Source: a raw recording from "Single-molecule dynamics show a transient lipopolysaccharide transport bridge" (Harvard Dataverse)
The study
The authors film single dye-labelled subunits of the machine that carries LPS from the inner to the outer membrane (LptA, B, C, D or E) in bacteria, inferred to be live Escherichia coli. Conditions include arabinose induction of LptC(G153R), wild-type LptC or an LptC-LptA fusion, and LpxC inhibition, each with controls.

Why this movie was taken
It is one of several tracking recordings comparing labelled LptC with and without extra wild-type LptC. This is the uninduced control (no arabinose). Grey spots: labelled LptC, the inner-membrane-anchored subunit (tag and dye unknown). TIRF lights only the cell side next to the coverslip; cell outlines are not shown. Single panel: first 150 of 400 frames, 0.10 s apart, 0 to 15.2 s; no stimulus. Spot-rich 30.7 µm square crop, enlarged to 0.080 µm per pixel, lightly smoothed, static background subtracted, fixed contrast (brightest objects saturate), no bleach or drift correction. Spots may vanish by bleaching, blinking or leaving the lit zone; some may be dye on the glass. Brightness and spot counts are not comparable between movies.

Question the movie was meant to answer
How do individual labelled LptC spots behave over time, whether moving or staying in place, when extra LptC is not induced?

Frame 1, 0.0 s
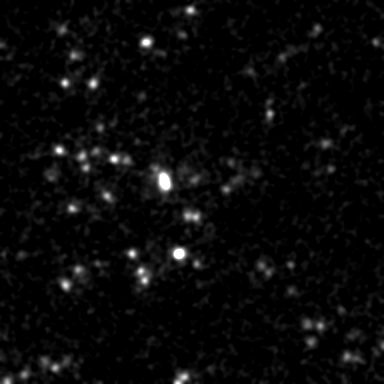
In these bacteria, presumably live *E. coli*, LptC works in the machine that carries newly made LPS out of the inner membrane. From other work, LptB2FG uses ATP to pull LPS from that membrane and passes it to LptC, which has a single membrane helix and a periplasmic domain. LptC hands it to LptA, whose subunits form a bridge across the periplasm to LptD/E in the outer membrane. Motion can therefore report assembly: LptC outside a bridge should diffuse in the fluid inner membrane, whereas LptC in a complete bridge should be held nearly still by its outer-membrane partner. With no arabinose, extra wild-type LptC is not induced to compete for sites, so this control samples the baseline mix.

At the start, labelled LptC appears as sparse, mostly separate spots, several in groups of two to four within a micrometre or two, close enough to share a cell, though no outlines confirm this. Some spots are compact, as expected of molecules that stay put during an exposure; fainter, smeared ones may be moving or lie deeper in the evanescent field. The few saturated objects, one elongated, probably hold several dyes, as clustered LptC or dye on glass. One frame cannot separate bridged from free LptC; persistence and displacement must.

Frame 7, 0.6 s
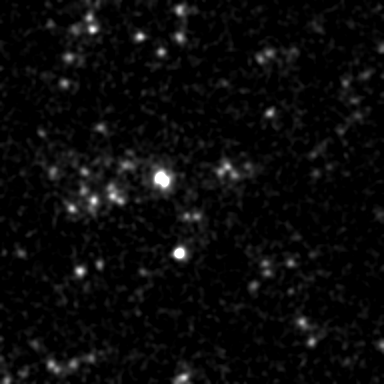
Labelled LptC already sorts into two behaviours within 0.6 s, as expected if some molecules are held while others roam the inner membrane. A close pair below the brightest object keeps its positions and spacing despite flickering, and several isolated spots also stay in place. These are candidates for LptC anchored through a bridge to the outer membrane, although dye stuck to the glass would look the same over so short a time.

Elsewhere, the loose group left of the brightest object rearranges from frame to frame, with spots blurring and reappearing a few tenths of a micrometre away. That speed fits diffusion of LptC outside a bridge, alone or with LptB2FG, but crowding makes individual identities uncertain. One pair farther down holds together for about 0.3 s, then smears and fades, which could be release, bleaching or movement out of the lit zone.

The elongated saturated object becomes two-lobed while its round neighbour stays fixed, so it probably contains or borders mobile LptC rather than being only a fixed speck.

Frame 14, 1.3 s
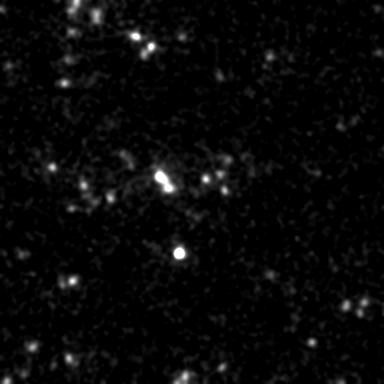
LptC keeps showing both behaviours, now sometimes within what may be a single cell. Near the lower edge, one spot holds its position in every frame while its neighbours shift, split and disappear. Among the upper spots, one stays within about 0.3 µm while another creeps roughly 0.8 µm toward it over 0.7 s. That wandering fits LptC moving in the inner membrane, alone or with LptB2FG. The fixed spots fit LptC held by a bridge, although dye on the glass is not excluded.

The close pair below the brightest object parts company. One member flickers and is lost after 0.9 s where it stood, suggesting blinking or bleaching rather than release followed by diffusion. The other dims to about half its starting brightness but keeps its place, so it remains a candidate for holding. The brightest object's two lobes, about 1 µm apart, trade brightness without separating further, so it probably holds several LptC molecules redistributing within one small area, perhaps one cell.

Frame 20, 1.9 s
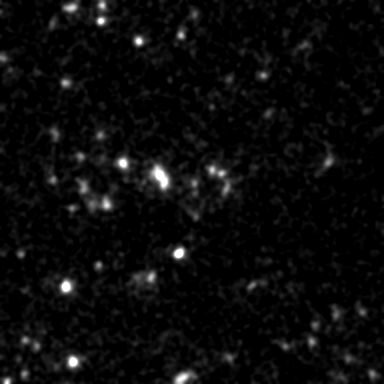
Several LptC signals go from diffuse to compact, which could mark mobile molecules being held, though nothing here shows bridge formation itself. Near the lower left, one spot dims and blurs, then sharpens by 1.6 s and holds still through 1.9 s. Higher on that side, a pair fades, reappears as two weak spots, then becomes one bright, compact spot about 0.7 µm from the original brighter member. Overlap of two molecules, unblinking, or return toward the glass explains this as well as capture by a bridge, and identity across the dim frames is uncertain.

Free-moving LptC still dominates the loose group left of the brightest object, which reshuffles each frame yet stays in the same few micrometres, as membrane confined to one or a few cells would require. An isolated spot toward the upper left and another toward the lower right keep their positions throughout, while the trio near the latter smears apart. The brightest object's lobes blend into a rod without drifting.

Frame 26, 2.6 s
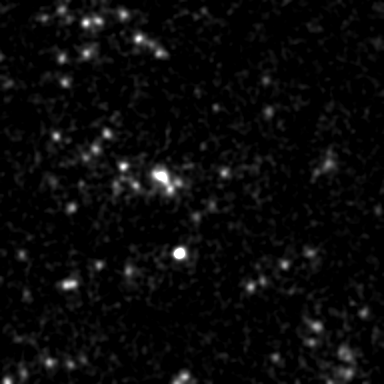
Most of the brief pauses prove temporary, so LptC that sits still for a few tenths of a second need not be bridged. The bright compact spot at the lower left elongates from 2.1 s and becomes two lobes several tenths of a micrometre apart, favouring two overlapping LptC molecules over the capture I allowed earlier. The spot below it, also a candidate for holding, spreads at 2.0 s, then weak spots appear in a row and brighten at changing places, as expected if LptC is moving again in the inner membrane.

Near the upper left, a compact spot becomes blurred at 2.2 s, then part of a line about 2 µm long, perhaps several LptC molecules along one cell.

The spot below the brightest object stays fixed and bright, leaving bridged clusters or dye on glass possible. To the right of the brightest object, a mobile group gives way to one spot that holds from 2.2 to 2.6 s, a new but short candidate. The brightest object shrinks toward its upper lobe while separate spots appear beside its lower end, supporting mobile LptC there.

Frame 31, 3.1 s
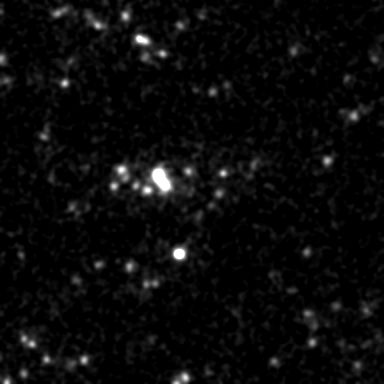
Labelled LptC continues to split into held and roaming signals, and one holding candidate grows stronger. The spot right of the brightest object has now stayed in place from 2.2 to 3.1 s while weaker neighbours appear and shift beneath it, fitting LptC restrained by a bridge beside mobile molecules, though dye on glass remains possible. At the far right, a diffuse signal breaks into two, then becomes one compact spot that holds from 2.8 s. Slowing or capture could explain this, but earlier pauses of this length proved temporary.

The lower-left two-lobed spot separates and wanders, further supporting two overlapping mobile molecules. Right of the fixed bright spot, a row of LptC spots about 3 µm long smears and fades within 0.3 s, probably through movement with some blinking, bleaching or loss from the lit zone.

The brightest object refills to a rod just over 2 µm long by 2.8 s, then shortens, so LptC may be redistributing along one cell rather than within the smaller patch I suggested earlier.

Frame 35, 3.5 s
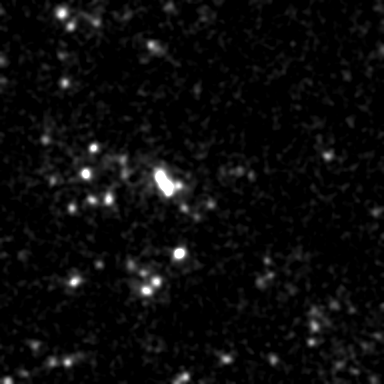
LptC's holding phases look finite, because the strongest recent candidate has now ended. The spot right of the brightest object keeps its position until 3.4 s, about 1.2 s in all, and at 3.5 s only diffuse, weak signal remains there and just beyond. LptC freed from a bridge and diffusing in the inner membrane would look like this, but bleaching of a held molecule beside mobile neighbours would too. The far-right candidate stays lit but creeps roughly 0.5 µm by 3.5 s, so slow movement in the membrane fits it better than capture.

To the left of the brightest object, the crowded LptC signals disperse after 3.1 s. Two spots farther out then sharpen in place, about 2 µm apart, and hold for 0.2–0.3 s. They could be mobile LptC slowing, or dyes brightening; their origin cannot be traced. Below the fixed bright spot, a faint close pair gives way to two brighter, more separated spots among shifting neighbours.

The fixed bright spot and an isolated upper-left spot persist unmoved, compatible with stable bridges or dye on glass.

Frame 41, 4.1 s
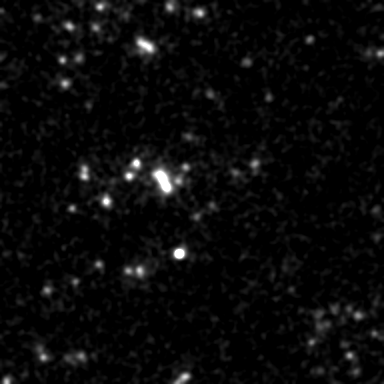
LptC's holding periods continue to end in different ways, and only some endings look like release. Of the two spots that sharpened left of the brightest object, the upper one stays put through 3.8 s and is gone in the next frame without smearing, which favours bleaching or blinking over diffusion away. The lower one dims, blurs, then gives a close two-lobed signal by 4.0 s, more like molecules moving in the inner membrane, though its identity is uncertain.

Closer in, one bright spot and a dimmer neighbour hold within about 0.2 µm throughout, while signals around them vanish or appear. LptC restrained by bridges beside free LptC would look like this. Below the fixed bright spot, several signals give way to one that pauses from 3.7 to 4.0 s, then two lie side by side: another short hold.

The brightest object briefly breaks into dimmer lobes at 3.7 s and refills, supporting several molecules that move or blink. The fixed bright and isolated upper-left spots still do not move.

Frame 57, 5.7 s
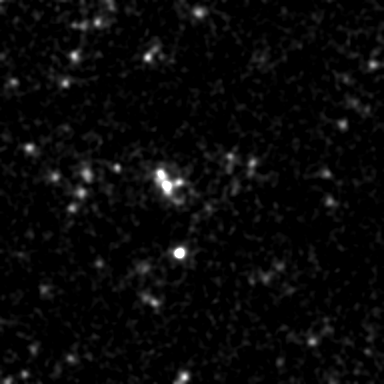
LptC labels that have not moved since the first frame temper my earlier emphasis on short pauses. Three modest spots, one at the upper left, one at the outer edge of the group left of the brightest object and one at the lower right, are lit in practically every frame so far, 5.7 s, and scatter by only about 0.05 µm. A bridge could hold LptC that long. But almost no mobile LptC appears around the upper-left spot, and the other two lie at the margins of mobile groups, so dye on glass is at least as likely.

Better bridge candidates sit among roaming LptC. Just right of the brightest object, one spot holds from 4.9 to 5.6 s and is gone in the next frame, favouring bleaching or blinking; near the top left, another holds from 4.9 to 5.7 s. The lower spot in the left group stays put while dimming after 4.6 s, then fades by 5.7 s, again favouring bleaching or axial movement over lateral escape. The close pair nearer the brightest object is gone by 4.4 s.

The elongated object at the top dims into shifting lobes within about a micrometre, suggesting several LptC molecules moving and bleaching or blinking. The brightest object resolves into two lobes about 1 µm apart again. The fixed bright spot is unchanged.

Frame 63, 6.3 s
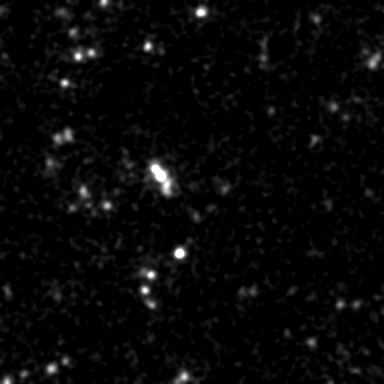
LptC held in one place keeps company with LptC that roams, and the longest-lived spots have not changed. The upper-left, lower-right and outer left-group candidates all keep their positions, flickering, and have now been lit for 6.3 s. Steadiness this long outlasts the spots seen among mobile LptC, so dye on glass becomes a stronger alternative to a bridge. A separate spot lower down, between the left group and the cells below it, drops within about 0.2 s at 5.9–6.0 s without moving, and a spot in the left group that held from 5.5 s also fades in place by 6.1 s. Both endings favour bleaching or blinking over release.

Left of the fixed bright spot, a compact signal forms at 5.8 s and creeps until 6.2 s, then resolves into two about 1 µm apart: probably overlapping mobile LptC, not one captured molecule. Near the top, another signal alternates between a compact spot and a smear or arc while staying within a micrometre or two, as expected of LptC diffusing in the membrane of one cell.

The brightest object's side spot vanishes after 6.0 s, by merging, moving or bleaching.

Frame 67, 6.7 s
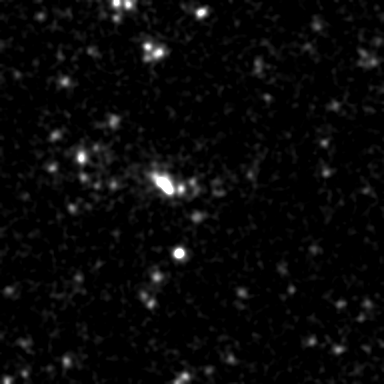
LptC that stays put continues to sit among LptC that roams, most clearly in one small patch near the top. There, one spot keeps its position throughout, while beside it a weak signal sharpens into a second spot by 6.5 s and a third signal joins at 6.6 s. This fits a bridged molecule with free ones diffusing or unblinking within a micrometre of it. The upper-left and lower-right spots also hold, now for 6.7 s since the first frame, but with no sign of LptC roaming around the upper-left one, so they say less about bridging.

Left of the fixed bright spot, the topmost LptC spot creeps roughly 0.5 µm in 0.4 s as those below merge and separate, consistent with slow movement in the inner membrane. In the left group, a diffuse signal becomes a bright, compact spot at 6.6 s; overlap or slowing could explain it, and its hold is too short to suggest capture.

The brightest object loses its upper end while signal strengthens about 1 µm lower and weak spots appear alongside, probably through redistribution plus blinking.

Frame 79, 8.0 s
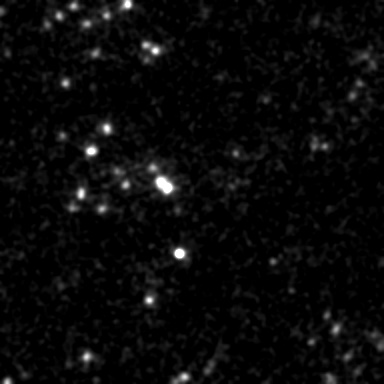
LptC's roaming pool stays restless while a few molecules remain held inside it. At the top edge, one bright spot keeps its place throughout beside a companion that fades by 7.8 s, and the right member of the small patch near the top stays while its companions fade and return. Both sit among mobile LptC and fit restraint by a bridge. The upper-left spot also stays put, lit for 8.0 s in all, but its quiet surroundings leave dye on glass at least as likely. Below the fixed bright spot, two signals linger within about half a micrometre until 7.9 s, then the upper one is nearly lost. That is looser than bridging and more like slow or locally confined LptC.

In the left group, the compact spot from 6.6 s is gone by 6.9 s. Weak, shifting signals follow, then several sharp spots by 8.0 s, as several spots also sharpen at the top left. Unchanged fixed spots argue against refocusing, leaving slowing, approach to the glass or unblinking.

The brightest object appears to stretch to about 3 µm at 7.1–7.5 s because a separate spot flickers just beyond its lower end. That spot drifts and fades by 7.9 s, so it may be mobile LptC in a neighbouring cell, while the main body shortens to two lobes.

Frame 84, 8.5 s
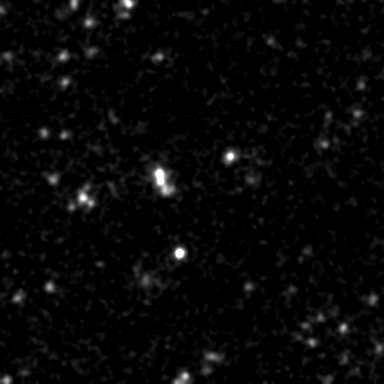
LptC that looks held still differs in how firmly it is held. The upper-left spot stays put, lit for 8.5 s since the first frame, as a bridge would allow, though dye on glass remains possible. In the small patch near the top, the companions are lost by 8.2 s and the remaining spot creeps about 0.5 µm before dimming. My earlier reading of this molecule as bridge-restrained now looks too strong; slow movement in the inner membrane fits better.

Right of the brightest object, a weak signal shifts slightly, then brightens and stays in place from 8.2 to 8.5 s. A mobile LptC slowing would do this, since less motion blur sharpens a spot, but it is still too brief to call capture.

Below the fixed bright spot, one LptC signal dims sharply at 8.1 s, returns to the same site, then is gone at 8.5 s, suggesting blinking at a held molecule. In the left group, two bright spots dim almost in place around 8.2 s. The upper one does not return, but the lower one's site is bright again from 8.3 s, within about 0.2 µm, so there blinking, or a second LptC arriving, is likelier than bleaching.

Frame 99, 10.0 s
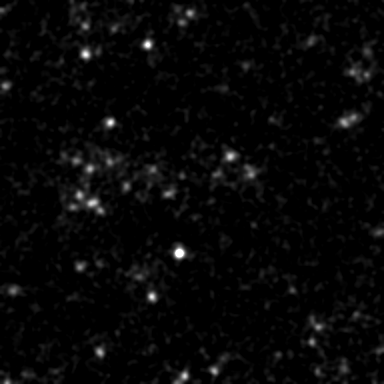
The brightest object behaves as a transient cluster of several LptC molecules, not a dye speck on the glass. It is still a saturated rod at 8.8 s, shows a compact core with side spots at 9.0 s, resolves into two dimmer lobes by 9.5 s and leaves only weak, scattered signals by 10.0 s. Outward diffusion within one cell could explain the spreading, but bleaching, blinking or axial movement probably adds to the loss. Signals that appear meanwhile in the left group lie several micrometres away, probably too far for membrane diffusion in that time.

The upper-left spot stays sharp until 9.6 s, having been lit and still since the first frame, and is gone in the next frame without a smear. Loss in one step favours bleaching or blinking of very few dyes over release. At the top edge, the spot held since 6.5 s also fades in place at 9.8–9.9 s, after about 3.3 s; lying in a cell-like group of mobile LptC, it is a better bridge candidate. Right of the brightest object, one LptC spot now holds from 8.2 to 10.0 s beside a shifting neighbour, another good candidate. Below the fixed bright spot, a signal lingers from 9.0 to 9.5 s, then a compact one appears about 1.5 µm away, fitting renewed motion or a second molecule.

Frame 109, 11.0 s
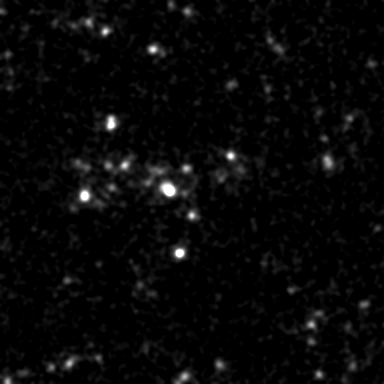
The brightest object's LptC signal refills, so its loss by 10.0 s was largely reversible, but what returns first is compact. A diffuse signal near the lower end of the old rod sharpens by 10.3 s, gains separate spots alongside at 10.5 s, then stays saturated from 10.7 to 11.0 s while moving no more than about 0.2 µm. The brightening probably means more than one LptC gathers there, or that dyes unblink or return toward the glass; its steadiness suggests restraint at that end of the cell, with mobile LptC around it.

Right of it, the LptC bridge candidate has now held for about 2.8 s beside shifting neighbours, further supporting restraint without excluding dye on glass. In the upper left, one spot stays within about 0.4 µm but becomes two-lobed, so a second LptC probably comes close. In the left group, weak signals give way to one saturated spot at 10.9 s, too brief to call capture. Below the unchanged fixed spot, LptC disappears at 10.5 s, returns within about half a micrometre, then weakens into scattered signals, through blinking or movement.

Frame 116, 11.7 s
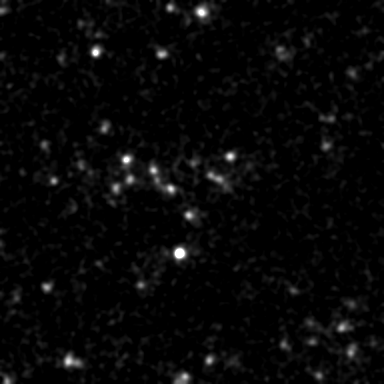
The patch of LptC at the brightest object thins out again without drifting away, and its members spread along a line as they would in one cell's inner membrane. The rod shrinks to a compact spot by 11.1 s, a second spot sharpens nearly 2 µm away at 11.2 s, and by 11.7 s only a dim chain joins the two sites. The main spot weakens almost in place, so bleaching, blinking or axial movement probably adds to lateral redistribution.

The saturated spot in the left group also dims in place and is lost by 11.6 s, a short hold. Nearby, three compact spots stay close to their sites from 11.4 to 11.7 s, perhaps slowed LptC, but too briefly to call capture.

Right of the brightest object, the bridge candidate reaches 3.5 s while its neighbours rearrange. The two-lobed upper-left signal becomes single, then dims and shifts about half a micrometre, favouring loosely confined LptC over a firm bridge. The fixed bright spot is unchanged.

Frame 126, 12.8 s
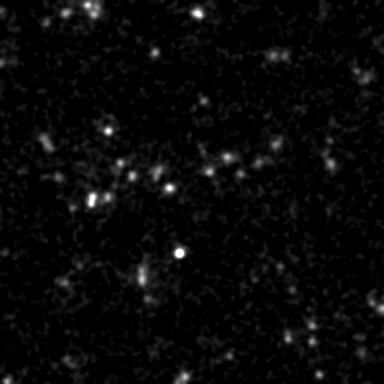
The strongest bridge candidate changes, but it does not plainly let go. Right of the brightest object, this LptC spot stays fixed and bright until 12.5 s, about 4.3 s in all and within about 0.03 µm. Between 12.5 and 12.6 s it dims and jumps about 0.2 µm, then keeps the new place to 12.8 s, with a row of weak spots around it. A single LptC released from its bridge should keep wandering. Two held dyes too close to resolve, one of which bleaches, would give the dimming and the shift together; release followed by a new hold close by is also possible.

Within the brightest object's patch, the lower end dims, then sharpens at almost the same site by 12.4 s and stays to 12.8 s, while the upper end shifts and blurs. Restrained LptC may therefore sit among the mobile molecules I inferred there.

In the left group, a bright two-lobed signal at 12.2 and 12.4 s gives way to two spots about 1 µm apart, as overlapping mobile LptC would. The loosely confined upper-left LptC smears into a faint haze, then reappears within about 0.5 µm. The fixed bright spot is unchanged.

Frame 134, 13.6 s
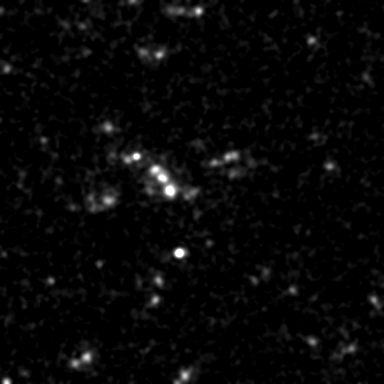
LptC in the brightest object's patch thins and refills once more, in line with several molecules sharing one cell. The lower spot blurs at 12.9 s, leaving weak signals; brightness rebuilds from 13.2 s and by 13.6 s forms a roughly 2 µm row of three lobes, the lowest near its old site. My suggestion of a restrained molecule there is weakened, since mobile LptC could revisit or unblink there. Up and left of it, two signals close from about 1.2 to 0.7 µm over 0.3 s, fitting slow membrane motion.

Right of the brightest object, the bridge candidate keeps the position it took at 12.6 s, dimmer but within about 0.05 µm, in every frame to 13.6 s. LptC is therefore still held there rather than set free. At the lower right, one spot stays put throughout, as it has since the first frame, at the margin of a mobile group, so dye on glass is a strong alternative; a neighbour that holds from 12.3 to 13.5 s among mobile LptC is a better candidate for a bridge.

Below the fixed bright spot, LptC resolves into a line. Its lowest member stays within about 0.2 µm from 13.0 s, dips at 13.5 s and is back at 13.6 s, suggesting a blinking, restrained molecule beside mobile ones in one cell.

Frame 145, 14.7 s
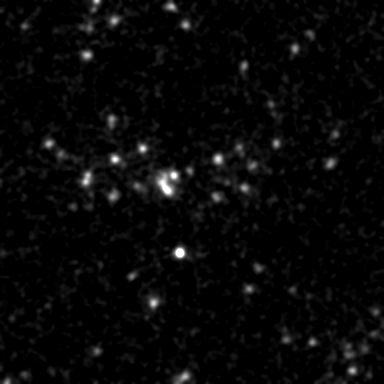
Some LptC stays restrained while its neighbours rearrange, even inside the brightest object's patch. Its lower spot holds its site until 14.1 s as those above fade, blurs at 14.3 s and is compact again within about 0.2 µm by 14.5 s. I was probably too quick at 13.6 s to weaken the case for a restrained molecule there, though repeated visits by mobile LptC remain possible.

Right of the brightest object, the long-held LptC keeps its place until 14.2 s and is then missing, leaving weak, scattered signals. Counting both positions, the site was occupied for about 6 s. The loss could be bleaching or release; the mobile neighbours make the two hard to tell apart.

Below the fixed bright spot, one LptC signal keeps its place within a few tenths of a micrometre for the full 1.1 s while the one above it disappears, so that line may also mix held and mobile molecules. A far-right spot holds too, and the lower-right spot remains where it has been since the start.

In the left group, a haze resolves into spots; one stays put from 14.0 s, brightening then dimming. The fixed bright spot has stayed saturated throughout, which now favours many dyes, perhaps on glass, over a single bridged LptC.

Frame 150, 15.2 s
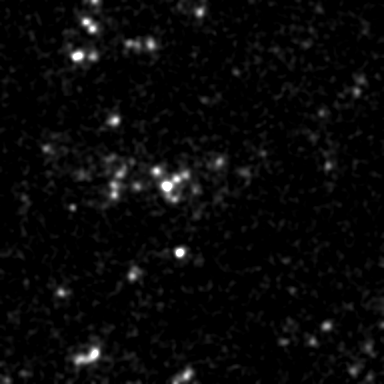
LptC ends this stretch as it began, with a few molecules held while most roam, as expected of a baseline mix of bridged and free LptC. The far-right spot, held in a cell-like group of mobile LptC for about 2 s, wobbles by a few tenths of a micrometre and dims, fitting loose restraint more than a rigid bridge. The lower-right spot keeps its place to the end, having been lit in every frame of the stretch; so steady a label at the margin of a mobile group may well be dye on glass.

At the lower left, a dim signal stays put and brightens from 15.0 s as a second appears about 1.6 µm away and closes in, like mobile LptC approaching a held one. The brightest object's rod contracts to a core that holds from 14.9 s while smaller spots rearrange around it, supporting restrained LptC among mobile molecules.

In the left group, two steady spots fade without obvious smearing, favouring blinking or bleaching. Above them, a haze sharpens at its old site, through slowing, unblinking or return toward the glass. The upper-left LptC creeps about 0.8 µm in half a second, consistent with slow membrane motion.

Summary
LptC links LPS extraction at the inner membrane to the LptA bridge. From other work, LptB2FG uses ATP to move LPS onto LptC and on along a bridge of LptA and LptD domains (PMC9972910). Bridged LptC should be nearly still and unbridged LptC should diffuse; in E. coli, another inner-membrane protein, TolA, loses its free motion when it is bridged to outer-membrane proteins (PMC5852019).

With extra LptC uninduced, both behaviours appear by 0.6 s and persist to 15.2 s. Most mobile signals blur, split and shift by tenths of a micrometre between frames, and over time they fill rod-shaped areas the size of cells. Many pauses last only tenths of a second. Inside these areas a few spots hold for seconds: right of the brightest object for about 1.3 s (to 3.4 s) and later about 6 s (8.2–14.2 s, with one 0.2 µm step at 12.6 s), and at the top edge for 3.3 s (6.5–9.8 s). Some holds end in place, favouring bleaching or blinking; others leave diffuse signal, as release might. The brightest patch spreads and refills, nearly vanishing at 10.0 s and returning by 11.0 s, so it probably contains several LptC molecules, most of them mobile.

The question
Partly. Without induction, labelled LptC shows a mixture: many spots move, some pause briefly, and a minority stay in place for seconds. The 3.1–3.5 s and 8.2–14.2 s stretches show holding beside motion. Stillness does not prove bridging. The stillest, longest-lived spots, including those at the upper left, lower right and outer left group and the saturated one, lie outside or at the edge of areas where LptC roams; many are probably dye on glass and should not count as bridges. Crowding, blinking and lost identities prevent a reliable bound fraction or dwell time here. This movie alone cannot show what extra LptC does; that needs matched induced recordings, cell outlines and tracking.

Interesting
1. Some spots never move: one at the lower right and one in the left group are lit for practically all 15.2 s, and the upper-left one from 0.0 to 9.6 s before vanishing in one frame. Fixed spots off the cells also occur in sister uninduced recordings with outlines. Persistence: sure; dye on glass: moderately sure. Test with outlines, LptD/E co-imaging and label-only controls.

2. The best bridge candidate, right of the brightest object, holds within about 0.03 µm for 4.3 s, then dims and steps 0.2 µm in one frame and holds again to 14.2 s. Two nearby held LptC molecules, one bleaching, or release followed by recapture are both guesses. The step: sure; cause: unsure. Test with sparser labelling and single-step bleaching analysis.

3. The brightest patch fills an area about 2.5 by 1.0 µm, the size of one cell, and empties and refills (8.8–11.0 s). When it refills, a compact spot stays near the lower end while others shift. One cell may have unusually many labelled LptC molecules, some restrained. Fairly sure of several molecules and of one cell; unsure of restraint. Test with membrane staining and faster tracking.

